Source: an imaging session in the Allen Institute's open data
# One picture in eight all but silences the VIP cells of a running mouse

VIP interneurons in visual cortex are best known for switching on when a mouse runs. This mouse ran about 1.5 kilometres in an hour, and most of its VIP cells stayed quiet. What little they did depended on which of eight familiar pictures was being flashed. The dependence showed in the grey gaps between flashes, when the screen was always the same. One picture shut down almost the whole population. Others let particular cells creep back over several seconds.

Underneath, something was building. The cells' response to a missing flash grew fivefold over the hour, and when the flashes finally stopped, all 21 cells became more active. The simplest reading is a slowly rising drive held down by a brake whose strength depends on the picture. The drive and the brake are inferences, because only the VIP cells were recorded.

## The circuit and the experiment

VIP cells, named for the vasoactive intestinal peptide they make, are inhibitory neurons that mainly inhibit other inhibitory neurons. Their chief targets are somatostatin cells, which restrain the dendrites of pyramidal cells and inhibit the VIP cells in return. Active VIP cells should therefore loosen the restraint on pyramidal cells. They receive input from frontal cortex and from the acetylcholine and noradrenaline systems. Earlier work shows that high contrast suppresses them (Millman and colleagues, 2020). Novel pictures drive them, whereas familiar ones suppress them and leave a ramp of activity between flashes (Garrett and colleagues, 2020).

The cells here lay in one plane 175 micrometres deep, in upper layer 2/3 of primary visual cortex, in a six-month-old male. They carried the calcium indicator GCaMP6f and were imaged 31 times a second. The mouse had been trained to lick when a repeating picture changed, and had seen these eight pictures in 48 earlier sessions. This was its first passive session, with no rewards, and only its second with omitted flashes.

Pictures appeared for a quarter of a second, separated by half a second of grey. The picture changed 349 times, and 188 flashes were omitted. Five minutes of grey came before and after this hour, followed by ten plays of a 30-second film. A trace of screen light in the recording confirmed the stimulus timing to within one imaging frame.

"Activity" below is the percentage by which a cell's fluorescence exceeds its resting level, with fluctuations of the surrounding tissue removed. That resting level is mostly background, so the percentages understate changes in dim cells. An "event" is a detected calcium rise, which probably marks a burst of spikes. Weak firing can go unseen.

## 1. Running is not enough to keep these cells active

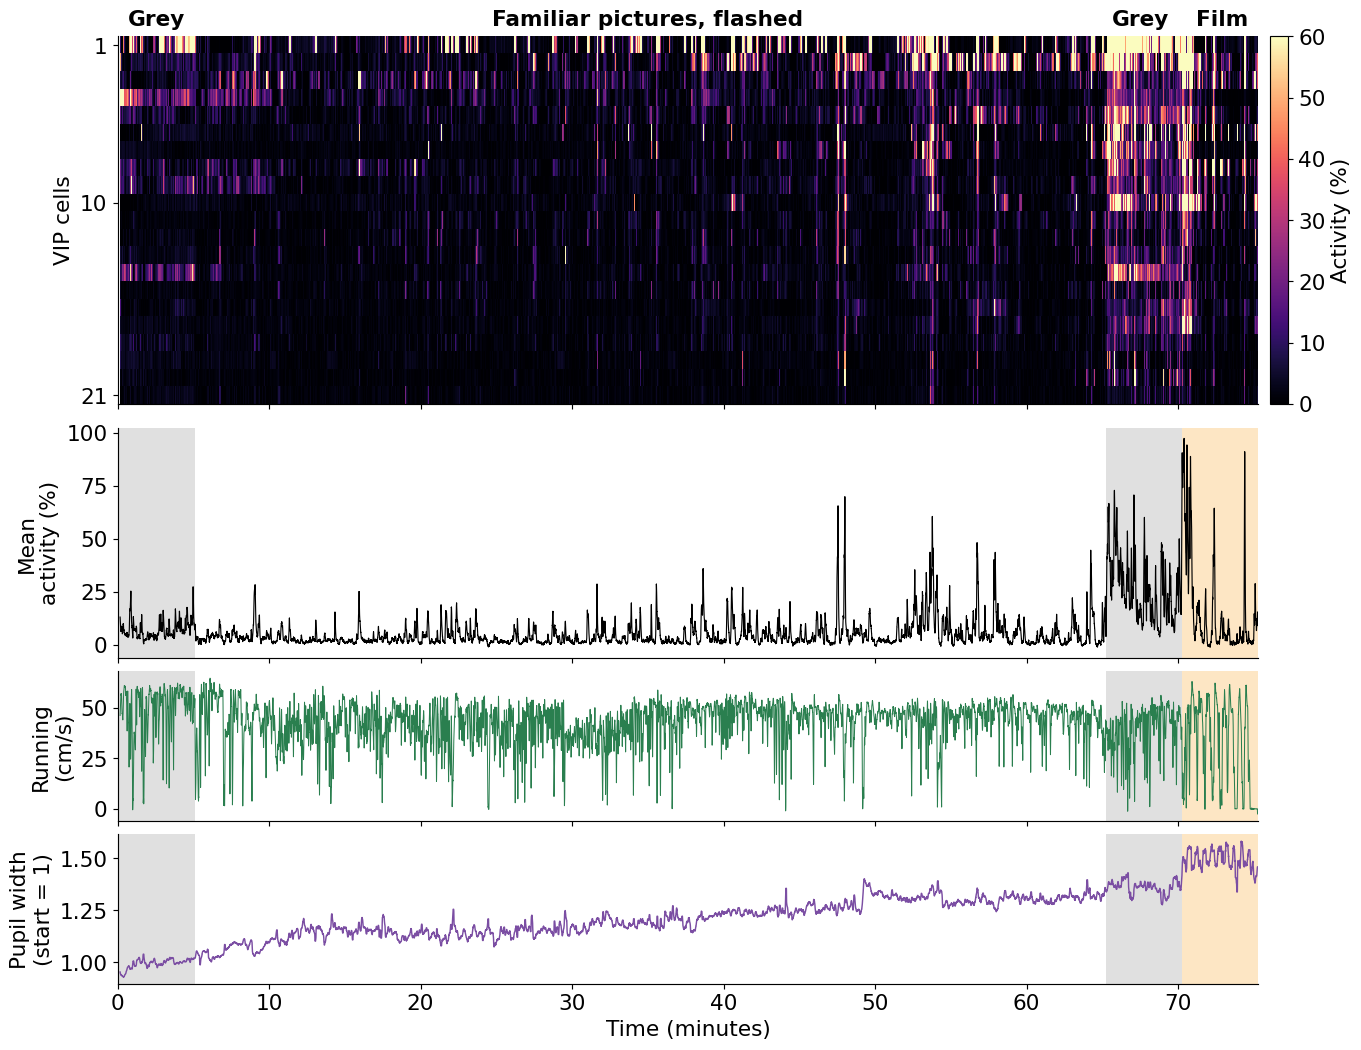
The mouse ran for 98% of the picture hour, at a median 46 centimetres per second. Yet the median cell produced only 1.7 events a minute, and 17 of the 21 produced fewer than three. A single cell, the top row in the figure, supplied 45% of all events. It was also one of the brightest, in which events are easiest to detect.

From second to second, population activity had no relation to speed (correlation 0.00, with single cells between −0.12 and 0.10). During 76 brief halts, activity slipped only from 5.2% to 4.6%. The cells did tend to rise and fall together, with a median correlation between pairs of 0.35, so they shared some influence other than speed.

This does not show that running has no effect, since the mouse offered almost no sustained rest for comparison. Acetylcholine-releasing axons in visual cortex have been reported to signal running in an all-or-none way (Yogesh and Keller, 2024). Such a signal would have been on nearly throughout, leaving other inputs to decide when the cells fired.

## 2. Each picture sets the activity in the grey that follows it

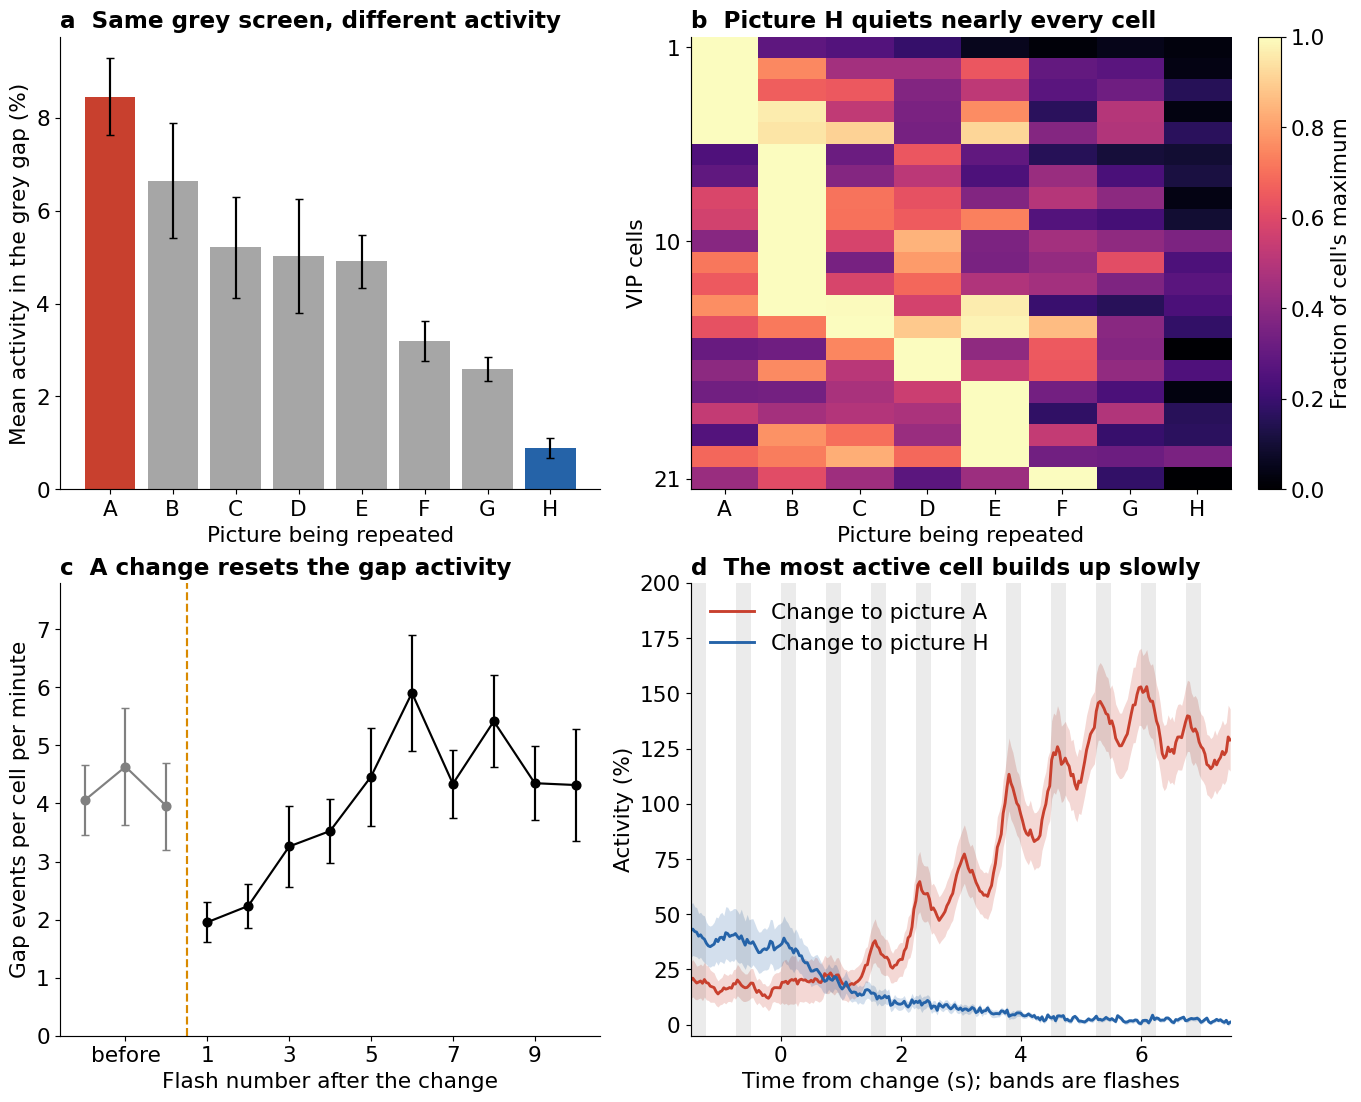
The pictures are lettered here by their effect. Once a picture had been shown a few times, mean activity in the gaps ranged from 8.5% for picture A to 0.9% for picture H (panel a; error bars are standard errors). Events differed even more, at 8.9 against 0.15 per cell per minute. Nineteen of the 21 cells distinguished the pictures beyond chance.

The cells agreed about the worst picture far more than about the best (panel b). Picture H gave the lowest activity in 17 cells, and it was lowest for 17 and 16 cells in the two half-hours taken separately. The highest activity was spread over six different pictures, and only nine cells kept the same favourite in both half-hours. Picture A owed its first place to the most active cell, but without that cell the range was still about sevenfold. A single gap's activity across the population identified the picture 46% of the time on held-out trials, against 12.5% by chance.

Running speed was similar for all eight pictures, at 40 to 44 centimetres per second, and pupil width differed by less than 2%. Gaze did not explain the picture effect either, since A and H remained far apart with the eye centred.

Gap activity was higher when the eye sat well off its usual position, as on 13% of flashes, at 7.9% against 3.9%. Two-thirds of that excess came from five episodes in the second half-hour. On the closing grey screen the eye's position made no difference, but its jumps, usually made as the mouse broke stride, were followed by a rise from 22% to 35%. Bouts of arousal could therefore explain the link as readily as a shifted view.

A likely mechanism for the picture effect is that each picture recruits a different amount of local inhibition, which outlasts the flash. Somatostatin cells are the natural source. They inhibit VIP cells, and in layer 4 they respond more strongly as a stimulus becomes familiar (Hayden and colleagues, 2021). Picture H may put especially effective contrast on this patch of the visual field. That is a guess, as the pictures themselves were not available to inspect. A picture-specific loss of excitation could look the same.

## 3. A change of picture resets the cells, and repetition brings them back

The mouse had been trained to watch for changes, but a change made its VIP cells quieter (panel c). Across 279 changes with no omission nearby, events in the next two gaps fell from 4.4 to 1.9 per cell per minute. That is a drop of 57%, with a 95% interval of 42 to 68%. Nineteen cells shared it. It came from leaving pictures A to E, since after the other three there was little to lose. Activity held steady when the picture simply repeated, and the drop was about as large when the mouse did not slow down. Two cells gave a small extra rise, about 1%, to the changed flash itself.

The population recovered by the fifth flash, about three seconds later, and the differences between pictures opened up as it did. In the first two gaps, all eight pictures gave between 0.8 and 3.1 events per cell per minute. From the sixth onward they spanned 0.1 to 11.

The most active cell shows this best (panel d). It averaged 99% in the gaps of picture A and 2% in those of H, yet it seldom answered the first flash of A. Its chance of an event rose from 12% in the first gap to 70% in the eighth. Starting from quiet, it switched on in 36 of 40 runs of that picture, after a median delay of 3.5 seconds. Its events came twice as often in the gaps as around the flashes. It needed no picture at all, averaging 165% on the closing grey screen. Its apparent favourite may just be the picture that suppresses it least.

Adaptation could produce this pattern. A fresh picture would recruit unadapted inhibition, which then weakens with repetition. Other work in this cortical area found that most somatostatin cells fade during seconds of stimulation while VIP cells grow more active (Heintz and colleagues, 2022). Any such fading must depend on the picture, however, because under H the activity died away and did not return.

## 4. The response to a missing flash depends on the picture before it

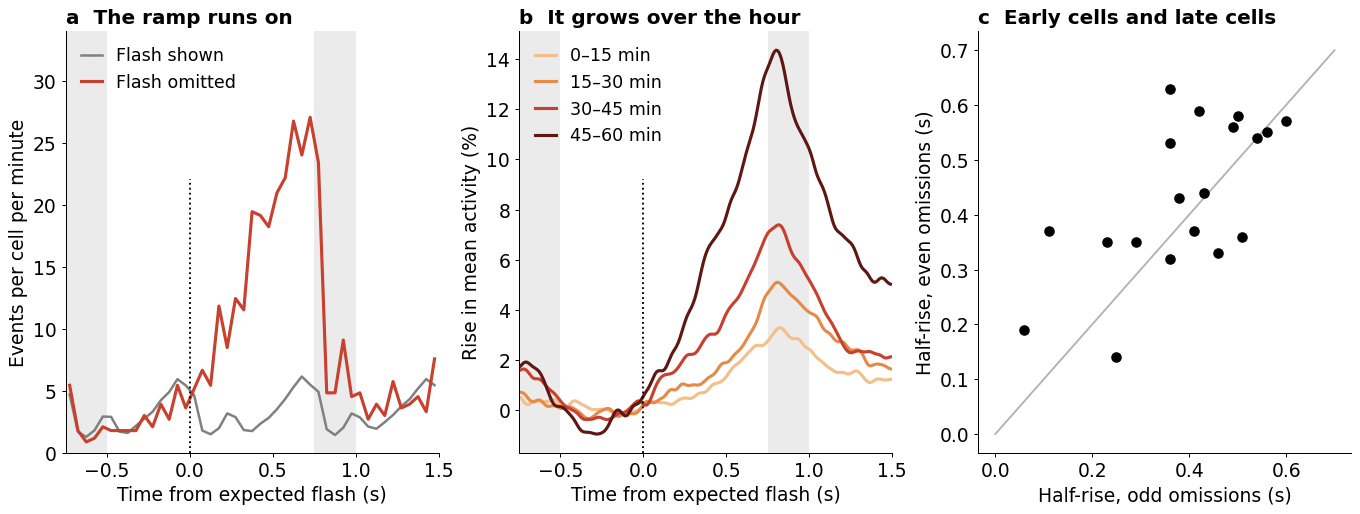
Nineteen cells responded to omissions, in the way already known for familiar pictures. Events climbed from about 2 per cell per minute early in the gap to about 5 when the flash was due. If none came, they went on climbing to 26 (panel a; grey bands are flashes). The next flash cut the rate back to 5 within about a tenth of a second, and the following gap was ordinary again. The mouse slowed slightly at omissions, but the cells responded as strongly when it did not.

The cells joined the ramp in a moderately repeatable order. They reached half their peak between 0.17 and 0.61 seconds after the flash was due, with a median of 0.41. The order agreed between alternate omissions with a rank correlation of 0.56 (panel c). A shared, fading inhibition would give such an order if the cells had different thresholds.

Less expected was that the ramp bore a trace of the preceding picture. The most active cell rose by 62% when A was omitted and by 1% when H was. The other strong responder rose by 57% for E and 8% for F. Late in the omission, about a second after any picture had been visible, the population identified that picture on 38% of held-out trials. Activity just before the omission did nearly as well, so most of this information was carried over. Allowing for that earlier activity left 25%, modestly above the 20% that shuffled labels reached at best.

Larger surveys have described the VIP omission signal as carrying no information about the picture (Najafi and colleagues, 2025). This field of cells carried some, but it need not be predicting anything. The preceding and the expected picture were the same, so an after-effect of the last flash is sufficient. Electrical recordings in this task show visual cortical neurons ramping straight through the moment of omission, with no special response when their preferred picture is the one missing (Nitzan and Buzsáki, 2025).

## 5. The ramp grows fivefold in an hour

The mean rise during an omission was 2.3%, 3.3%, 5.6% and 11.1% in successive quarter-hours (panel b). It was larger at the end than at the start in 20 cells, and the trend was individually reliable in 11. Without the two strongest responders it still grew from 1.7% to 6.3%. The number of cells clearly recruited by one omission rose from one or two to about five.

The growth was not special to omissions. Events in ordinary gaps rose nearly fourfold, from 1.4 to 5.1 per cell per minute, although they levelled off after the third quarter. That fits a general gain in excitability, but a growing anticipation of every flash could also raise both. Running speed barely changed between the first and last quarters, at 43 and 45 centimetres per second. The median cell's resting brightness above background fell by 9%, and the growth was unrelated to whether a cell dimmed or brightened, which argues against optical drift.

The pupil did change, widening steadily by 16% between those quarters. Rising arousal, acting through acetylcholine or noradrenaline, is therefore a plausible cause. But pupil size and elapsed time were too closely tied to separate, and the pupil predicted nothing further once time was accounted for. A slow weakening of inhibition would fit too. Nitzan and Buzsáki also saw omission responses grow within sessions.

One cell's flash response went the other way. It was the only cell clearly driven by a repeated flash, and only by picture F, rising from about 0.14 seconds after onset to a peak at 0.30. That response shrank from 21% in the first quarter-hour to 4% in the last. The cell had not been lost from view, because it was vigorous later in the film. Its direct visual drive seems to have faded while its neighbours' gap activity grew.

## 6. The same grey screen means something different an hour later

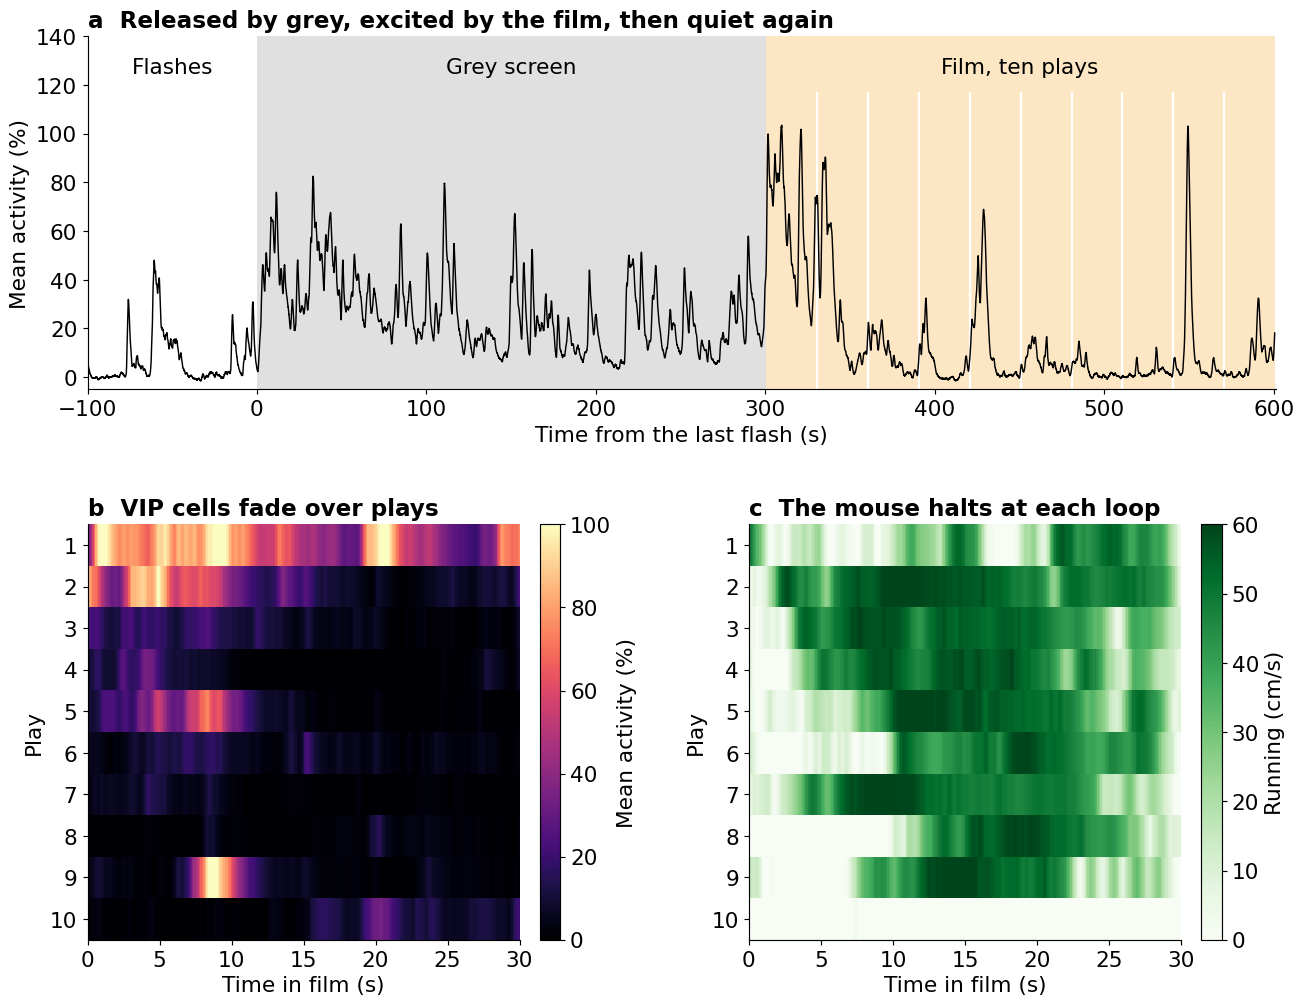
When the flashes ended, mean activity went from 4.7% in the last five minutes of pictures to 26% in the five minutes of grey (panel a). All 21 cells increased. The climb continued far beyond the span of an omission, reaching a first peak about 11 seconds after the last flash and a slightly higher one at 33. Activity averaged 42% over the first minute and was still 20% in the fifth. The mouse, meanwhile, ran a little more slowly. An omission thus seems to expose only the first second of a much longer release, although this transition happened just once.

The identical grey screen at the start of the session had produced only 7%, or 12% against the resting level of the whole picture hour. At least 17 cells were more active the second time, and activity remained two to three times as high at matched running speeds. The pupil was 36% wider.

The flashes suppressed the cells from the outset, cutting activity from 10% in the minute before they began to 2.7% in the minute after. Yet the pictures cannot take all the blame. With no pictures and a fast-running mouse, the median cell gave just 0.9 events a minute on the opening grey, against 11 on the closing grey. Sustained, widespread activity on grey apparently needed whatever had accumulated during the hour. The early overshoot could be a rebound from prolonged inhibition, and the later plateau could reflect the higher drive.

## 7. A film excites the cells for less than a minute

Visual stimulation did not always suppress these cells. The first play of the film raised mean activity to 64%. Sixteen cells exceeded their level on the preceding grey, and the median cell went from 16% to 35%. The second play gave a mean of 29%, about the same as grey, and the third only 9% (panel b). Every cell was less active over the last eight plays than in the first. Counting only moments of fast running, activity still fell from 49% to 9% by the third play, and the pupil stayed wide.

The mouse kept reacting as its VIP cells faded. It slowed in the film's last seconds and halted within a second of all nine points where the film looped, and it sat out the last play entirely (panel c). In plays three to nine, the cells were most active in the first 12 seconds, at 15% against 2.5% afterwards, although the mouse ran faster in the later part. One cell resisted the fading, rising by 95 to 160% around the film's opening on eight of ten plays. The scene and the halt coincide, so either could be its trigger.

The two large late bursts, in plays five and nine, both peaked as the mouse picked up speed about eight seconds into the film. Both began before it did so, however, and later restarts in other plays brought no such burst. Running onset alone is unlikely to explain them.

The fading resembles the known switch of VIP cells from being driven by novel pictures to being suppressed by familiar ones, here within about a minute. The mouse may have seen the film before, so what wore off was perhaps its freshness within the session.

## What this suggests about the circuit

In this one mouse, VIP activity changed on three time scales while running stayed almost constant. A flash cut it off within a tenth of a second. The identity and repetition of the picture set its level over a few seconds. Its overall strength grew across an hour.

If these cells relieve pyramidal dendrites of inhibition, as other work indicates, that relief was far from a uniform accompaniment of running. It would have been greatest in prolonged blankness late in the session and at the start of the film, and almost absent under one well-known picture. The proposed brake makes a testable prediction: somatostatin cells in the same patch should respond most persistently to picture H, and silencing them should erase much of the difference between pictures.

